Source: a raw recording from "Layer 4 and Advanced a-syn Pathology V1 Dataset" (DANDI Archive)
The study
Alpha-synuclein preformed fibrils, which seed Lewy-like aggregates, were injected into mouse primary visual cortex (V1), and neuronal calcium was imaged there in living mice: layer 4 at 3-6 months, and Thy1-jRGECO1a mice at a late stage (11-13 months). The file does not say whether this mouse received fibrils or was a control.

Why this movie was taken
It is one of many runs collected to follow V1 activity at advanced pathology, here 13 months after injection. The run is labelled DG, read as drifting gratings; stimulus times are not stored. Two-photon imaging of jRGECO1a, a red calcium indicator in excitatory neurons that brightens when they fire; it does not label aggregates. Left: fluorescence, fixed contrast. Right: same field, dF/F against each pixel's 30th percentile in this clip, 0% (black) to +83% (white); fine speckle is noise, embossed edges are tissue motion. Raw frames 12-611 of 1500 at 10 Hz, averaged in fours (0.4 s per frame), 0 to 59.6 s of clip time. Frames were rigidly aligned and smoothed in time and space, so brief events are blurred; bleaching is not corrected. Scale not recorded; the view may be rotated or mirrored.

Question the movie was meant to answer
Does calcium fluorescence in V1 change during a visual stimulation run, and if so when, where and in how much of the field?

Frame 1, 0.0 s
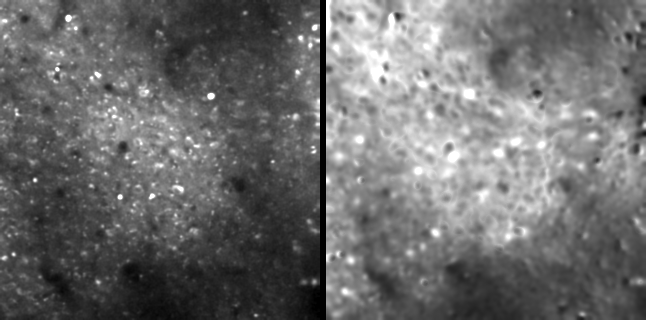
This is the primary visual cortex of a living mouse, where excitatory neurons carry jRGECO1a, a calcium sensor. When such a neuron spikes, voltage-gated channels admit calcium, the sensor brightens, and the signal fades within a few tenths of a second as pumps clear the ion (half-decay 0.11-0.18 s in V1 of anesthetized Thy1-jRGECO1a mice; PMC6181368). Between the cell bodies lies neuropil, a mesh of dendrites and axons whose pooled glow follows local population activity. In healthy V1, gratings drive subsets of neurons tuned to orientation and direction. The run asks whether this network still responds 13 months after injection, when seeded alpha-synuclein could have damaged synapses and cells, though this animal's treatment is unknown.

The network starts in a raised state: neuropil through the centre and toward one corner sits well above its own low level, and scattered compact spots, probably active somata, stand out further. Broad dim regions, probably shaded by overlying vessels, rise less. Widespread firing would explain this, but uncorrected bleaching also makes the opening look high, so the later time course must decide. Paired bright and dark edges on some cells are tissue motion. The small, intense puncta in raw fluorescence may be sensor stored in lysosomes, known for jRGECO1a (PMC4846379), or age pigment; they cannot be read as aggregates.

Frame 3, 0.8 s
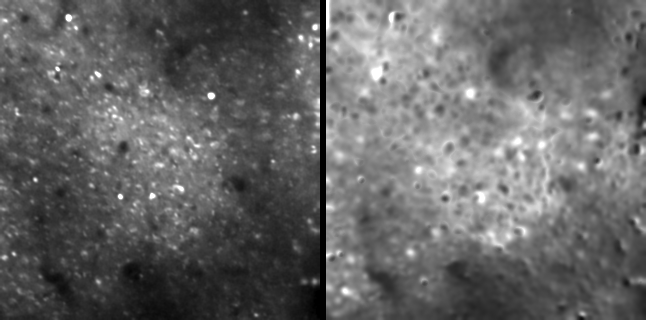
The raised opening state is subsiding, probably because the shared input that lifted it is easing while neurons clear calcium. Neuropil hardly changes in the first 0.4 s, then falls, most on the side that began brightest (from about 66% to 56% above baseline), while a patch in the centre and beyond it loses less (about 59% to 54%). Population activity is therefore probably outlasting the decline there.

Individual neurons diverge too. One soma beside a dark round profile, intense at the start, fades almost into its surroundings, and another nearby weakens, whereas two others stay bright and one near the centre gains contrast. That last cell's crescent shape leaves room for motion. As neuropil falls, more dark round profiles stand out, probably somata that were not firing or small vessels.

The network loses only about a tenth of its elevation in 0.8 s, far slower than jRGECO1a decays in such mice (half-decay under 0.2 s; PMC6181368), so firing is probably tapering rather than already over. Such uneven loss is hard to get from bleaching alone, though bleaching may add to it. Without stimulus times, a waning grating response and a spontaneous or arousal-linked event look alike.

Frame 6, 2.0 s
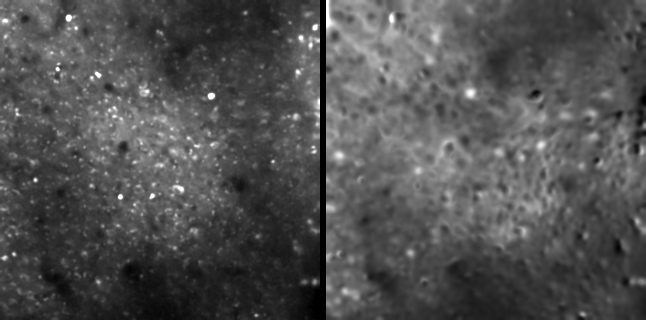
The shared calcium signal keeps clearing, and the central patch that outlasted the rest at 0.8 s is now falling too. Its neuropil dims step by step over 1.2 s until it stands only slightly above its surroundings, while the neuropil toward the corner beyond the upper-left cells keeps some of its elevation. Input to the central network has probably dropped, leaving pumps and exchangers to remove calcium faster than new spikes admit it.

Somata do not follow in unison. Several in the central cluster weaken, and one near the bright corner fades into the neuropil, yet one above the centre stays strong throughout, so it is probably still spiking or clearing calcium slowly. That contrast argues against bleaching alone, although bleaching could share in the general decline.

The crescent-shaped cell noted earlier also fades; because it lies on an intense, persistent punctum, its apparent gain may have been motion rather than firing. No new response appears.

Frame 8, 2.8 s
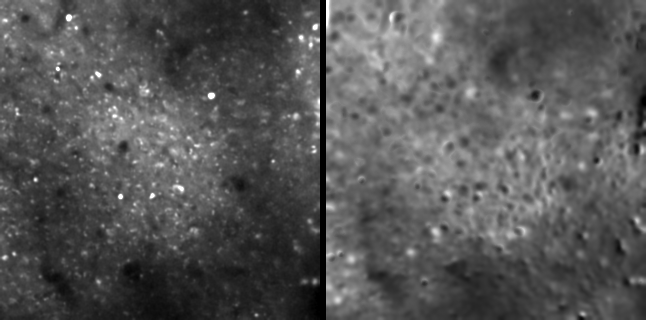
The network is changing which neurons are active while its shared calcium signal stops falling. Neuropil reaches a trough at 2.0 s and edges up by 2.8 s, from about 31% to 33% above baseline across the field, so input has probably caught up with clearance and slightly overtaken it.

The soma above the centre that had outlasted its neighbours now loses over a third of its signal, mainly in the last 0.4 s, and one toward the left edge and another left of centre fade too. So quick a fall suggests the first cell had been kept bright by continued spiking, now stopped or slowed, rather than by slow calcium clearance. Stronger paired edges nearby show tissue movement, which may have sharpened these losses.

Meanwhile, a soma below the centre brightens by 2.4 s and stays high, and one in the lower-left part of the field also gains; both have probably begun firing. Bleaching cannot produce such rises. This sparse turnover could be tuned neurons responding to a new grating direction or spontaneous firing; without stimulus times, neither can be assigned.

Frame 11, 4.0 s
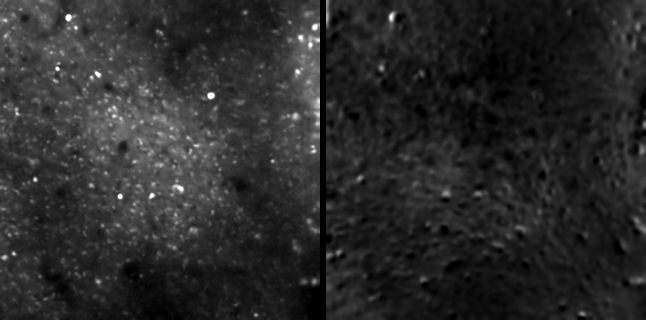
The network now falls quiet together: the shared firing that held calcium up through 2.8 s has probably stopped, letting pumps and exchangers clear the ions almost unopposed. Neuropil across nearly the whole field drops steeply by 3.6 s, then more slowly by 4.0 s, from about 33% to 9% above baseline overall, with a faint remnant around and below the centre. The slow decline of the first three seconds was therefore probably firing sustained at a falling level, and this is its end.

Neurons that stood out fade too, including the soma near the bright corner and the one that had just brightened below the centre. The dark round profiles lose contrast as the neuropil around them dims, as expected of weakly responding cells or vessels.

Bleaching should not accelerate this way, and puncta staying sharp argue against a large focus shift. The remaining paired edges are mostly motion. Stimulus offset or a spontaneous change in brain state could each explain the silence.

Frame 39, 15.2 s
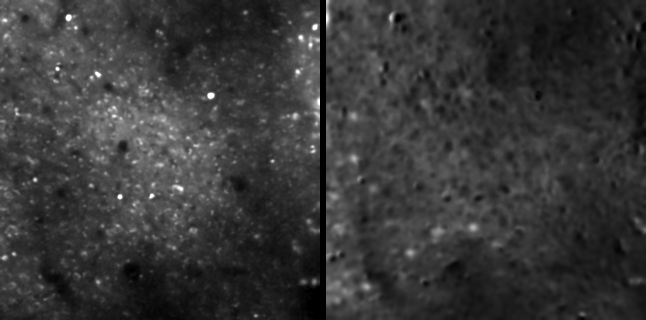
V1 keeps swinging between shared active states and lulls, and each return recruits a partly different set of neurons. The quiet at 4.0 s reverses by 4.8 s: neuropil climbs to peaks near 6.0 and 7.6 s, about 25% above baseline, before sinking to a low near 9.2 s. As it falls, somata clustered toward the left edge and others in the lower field are still bright at 8.4 s, so they probably keep spiking after shared input has eased. A lower plateau near 10.8 s ends in a deeper low around 13 s.

During the latest rise, two somata in the lower part of the field already stand out at 14.4 s, before most of the neuropil has risen. A third between them and several toward the left edge follow. They are probably spiking strongly while pooled synaptic input lifts the surrounding mesh; the far upper corner responds less.

Such recoveries rule out bleaching as the main cause, and the fixed puncta keep their contrast while neuropil swings, so focus shifts can add only a little. Lows about 4 to 5 s apart would suit repeated gratings, but fluctuating arousal could also drive them.

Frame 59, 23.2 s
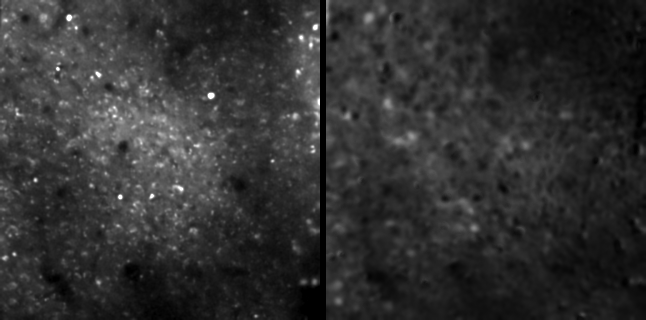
V1 passes through two field-wide lulls and is now recovering from the second, with some of the same neurons recruited each time. Neuropil collapses from 15.2 to 16.4 s, recovers partly by 19.6 s, falls to its floor at 20.4-21.2 s, then climbs, most clearly toward the upper-left cells. It remains below its 15.2 s level, especially in the lower field.

Below the centre, one soma active at 15.2 s is bright again near 18.0 and 22.8 s, before neuropil reaches its peak, while a close neighbour lights up at 15.6 s and holds the signal from 19.2 to 20.0 s. Such ordered alternation between adjacent cells suggests different inputs or tuning. A soma and a nearby pair in the upper-left network also join, while the left-edge cells bright at 15.2 s do not.

The second collapse comes about 4 s after the first, and the active states at about 15.2, 19.6 and 23.2 s are similarly spaced, as regular stimulus cycles could produce. Fixed puncta keep their contrast through both lulls, so a periodic focus shift is an unlikely cause, though rhythmic arousal remains possible.

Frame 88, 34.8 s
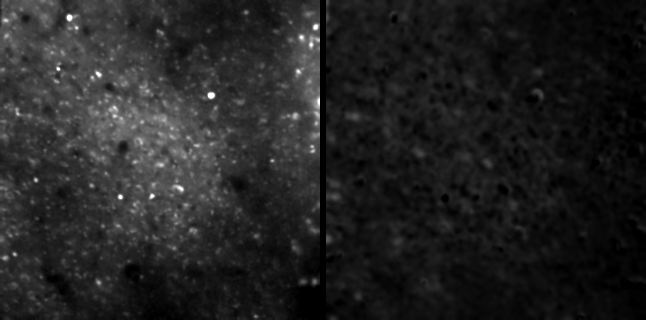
V1 is just emerging from the third field-wide silence of this stretch, after weak recoveries in which different neurons took turns. Calcium drops to the floor at 24.4-25.2 s and again at 28.4-29.2 s. Between these, a row of somata in the upper-left network lights up by 26.0 s, and pooled neuropil peaks later, near 27.6 s. Two of those upper-left cells return at 30.0-30.8 s over low neuropil, one mostly fading by 31.2 s; by 32.0 s a small group nearer the centre has lit up, one member close to the pair active at 23.2 s. Such sparse firing over quiet neuropil, repeated from one recovery to the next, suggests selective inputs rather than a shared burst.

Calcium then collapses across the field by 32.8 s and stays at the floor through 33.6 s. Fixed puncta keep their brightness and sharpness, which argues against loss of excitation light and against a large focus shift. Neuropil recovers only faintly by 34.8 s, with a few somata and a streak, possibly a neurite, beside the 30.8 s cell.

The silences follow one another at intervals near 4 s, a regularity that repeated stimuli would explain well. Bleaching may lower the later levels.

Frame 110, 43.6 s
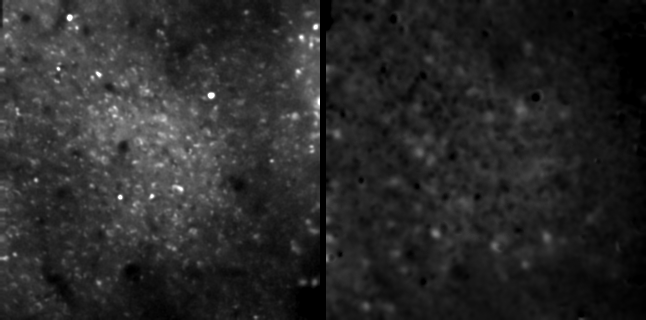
V1 goes through two more field-wide silences and rebounds after each, reusing some neurons while adding others. The faint recovery at 34.8 s gives way to a long silence at 37.2-38.4 s. Neuropil then jumps to a moderate peak at 39.6 s, strongest in the lower field, where several somata stand out. It dims by 40.0 s, leaves only a lower remnant at 40.8 s, and stays at the floor from 41.2 to 42.0 s, probably as pumps clear calcium after shared input drops.

Recovery begins by 42.4 s with a soma left of centre, already faintly raised at 34.8 s. It peaks near 43.2 s as neuropil returns, then weakens as lower-field cells brighten. Two of those were active at 39.6 s, so selective drive probably returns to the same cells.

One fixed punctum stays above baseline through the second silence and darkens on recovery, a sign of slight tissue movement; puncta as a group barely change, so movement or focus cannot account for the neuropil swings. Successive silences and rebounds again lie about 4 s apart, which fits repeating stimuli better than irregular arousal, although a slow internal rhythm could do the same.

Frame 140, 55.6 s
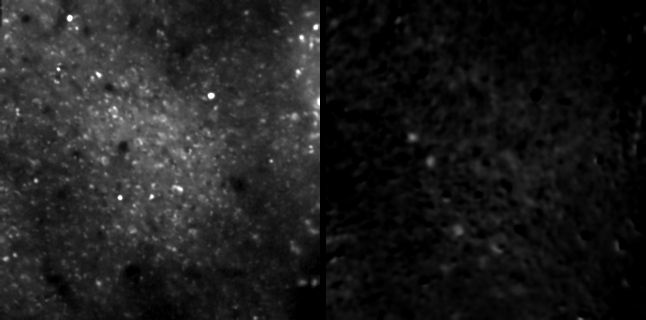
V1 has gone through three more field-wide silences, and the active part of the field shifts between them. Neuropil fades from the top of the field first after 43.6 s, with the lower field holding out past 44.8 s, and reaches the floor at 45.6-46.0 s while two isolated somata stay bright. The rebound at 47.6 s is strongest in the lower field; after another silence at 48.4-48.8 s, the next, at 50.8 s, is strongest in the upper field and lights many somata there. The two rebounds probably engage different sets of inputs. Neuropil clips to black again at 52.8-53.2 s, probably because shared input lapsed and pumps cleared the calcium.

Two adjacent somata near the centre brighten from 53.6 s and hold through 54.4 s while the neuropil around them stays quiet, so they probably spike on selective input. By 55.2 s they no longer stand out; two other cells left of centre do, the lower one close to a cell raised at 43.6 s, and another joins below the centre at 55.6 s. Neuropil returns only faintly, below its 43.6 s level.

Fine specks visible until 54.4 s give way to dark spots by 55.2 s, so a small tissue shift may exaggerate this handover. Silences recur about every 3 to 4.5 s, continuing the earlier rhythm.

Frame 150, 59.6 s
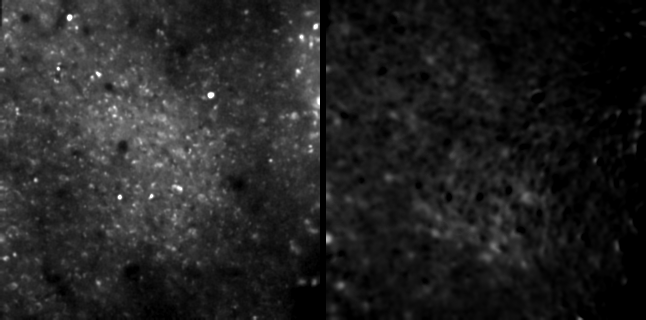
V1 drops into another silence, then leaves it in two steps: scattered neurons first, the pooled network later. The rise at 55.6 s was only a brief upswing; neuropil goes first, while a few lower-field somata are still bright at 56.0 s, and nearly all cells are below baseline by 56.4 s and stay there at 56.8 s. By 58.4 s, widely spaced round somata stand out, two above the centre and others in the lower field and at the left edge. They persist at 58.8 s over mostly quiet neuropil, so selective firing is probable.

By 59.6 s neuropil has risen broadly, most below the centre and little along the far right side, and those somata no longer dominate. Shared input has probably returned, but puncta turning dark show slight tissue movement, which may exaggerate the handover or accompany an arousal change.

This silence follows the last by about 4 s, in step with the earlier lulls. Fluorescence therefore changes repeatedly, and with a fairly regular rhythm, across most of the field. That makes visual drive more likely than irregular arousal, but without stimulus times it is not proven, and nothing here can be assigned to pathology.

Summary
Excitatory V1 neurons carry jRGECO1a, which brightens as spikes admit calcium and dims as pumps clear it; neuropil reports pooled local activity. The network began about 46% above baseline, tapered unevenly through 2.8 s and fell to about 9% at 4.0 s, then rebounded to about 25% near 6.0 and 7.6 s. It went on alternating between partial recoveries and field-wide lows near 9.2, 13, 16.4, 20.8, 24.8, 28.8, 33.2, 37.2, 41.6, 45.6, 48.4, 53 and 56.8 s, a rhythm of about 4 s. Each cycle tends to rise over two to three seconds and collapse in about one.

Individual somata partly escaped the shared rhythm, staying bright over quiet neuropil or leading its return. Later peaks were weaker, through adaptation, lower arousal or bleaching. Fixed puncta kept their contrast within about 2% while the neuropil around them swung by about 6% (standard deviations), so focus shifts and lamp changes explain little of the rhythm; small tissue movements still distort cell edges.

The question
The movie answers this largely. Fluorescence clearly changes: the whole-field opening elevation subsides by 4.0 s, then neuropil rebounds and dims repeatedly until 59.6 s. The opening is strongest in the upper left and centre. Later swings span most of the field, about 15-18% between high and low states from the upper left through the centre to the lower field, and are weakest in the shaded upper corner and toward the far right edge. Scattered somata add local changes, clear at 2.8, 8.4, 15.2 and 43.6 s. Rebounds rule out bleaching as the cause.

Gratings are the probable driver. A 4 s rhythm also appears in two other grating runs from this mouse and one from another, with peaks within about 0.5 s of each other when timed from the start of recording; it is absent from a further mouse's grating run and from the one spontaneous run compared. In other work, V1 neuropil follows gratings more reliably than nearby somata (PMC5519560). Without stimulus times or known treatment, the movie still cannot prove visual responsiveness or show an effect of alpha-synuclein.

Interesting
1. The network follows a cycle of about 4 s. Grating entrainment is the likeliest cause, a slow internal rhythm less so. I am confident of the rhythm and fairly confident that it is tied to the recording clock. Align all 1500 raw frames to stimulus, pupil and locomotion records, and compare with a grey-screen run in the same mouse.

2. Two adjacent somata below the centre prefer different moments of that cycle. One brightens during the rise (about 14.8, 18.0, 22.8, 50.4 and 58.4 s), its neighbour about 1.2 s later near the peak (15.6, 19.6, 24.0, 31.8 and 56.0 s), and the order holds in both halves of the clip. They could respond to different parts of each stimulus, such as onset and later motion, or take inputs with different delays. Neither fires every cycle, which would suit orientation tuning. Confidence is moderate; known directions over many repeats would test it.

3. Sparse somata sometimes brighten before neuropil, as at 14.4, 53.6 and 58.4 s. Selectively driven cells may precede broader recruitment, but temporal smoothing could blur this order. Confidence is low. Faster, unsmoothed imaging across many cycles, then holographic activation of those cells, would test whether they lead or recruit the network.

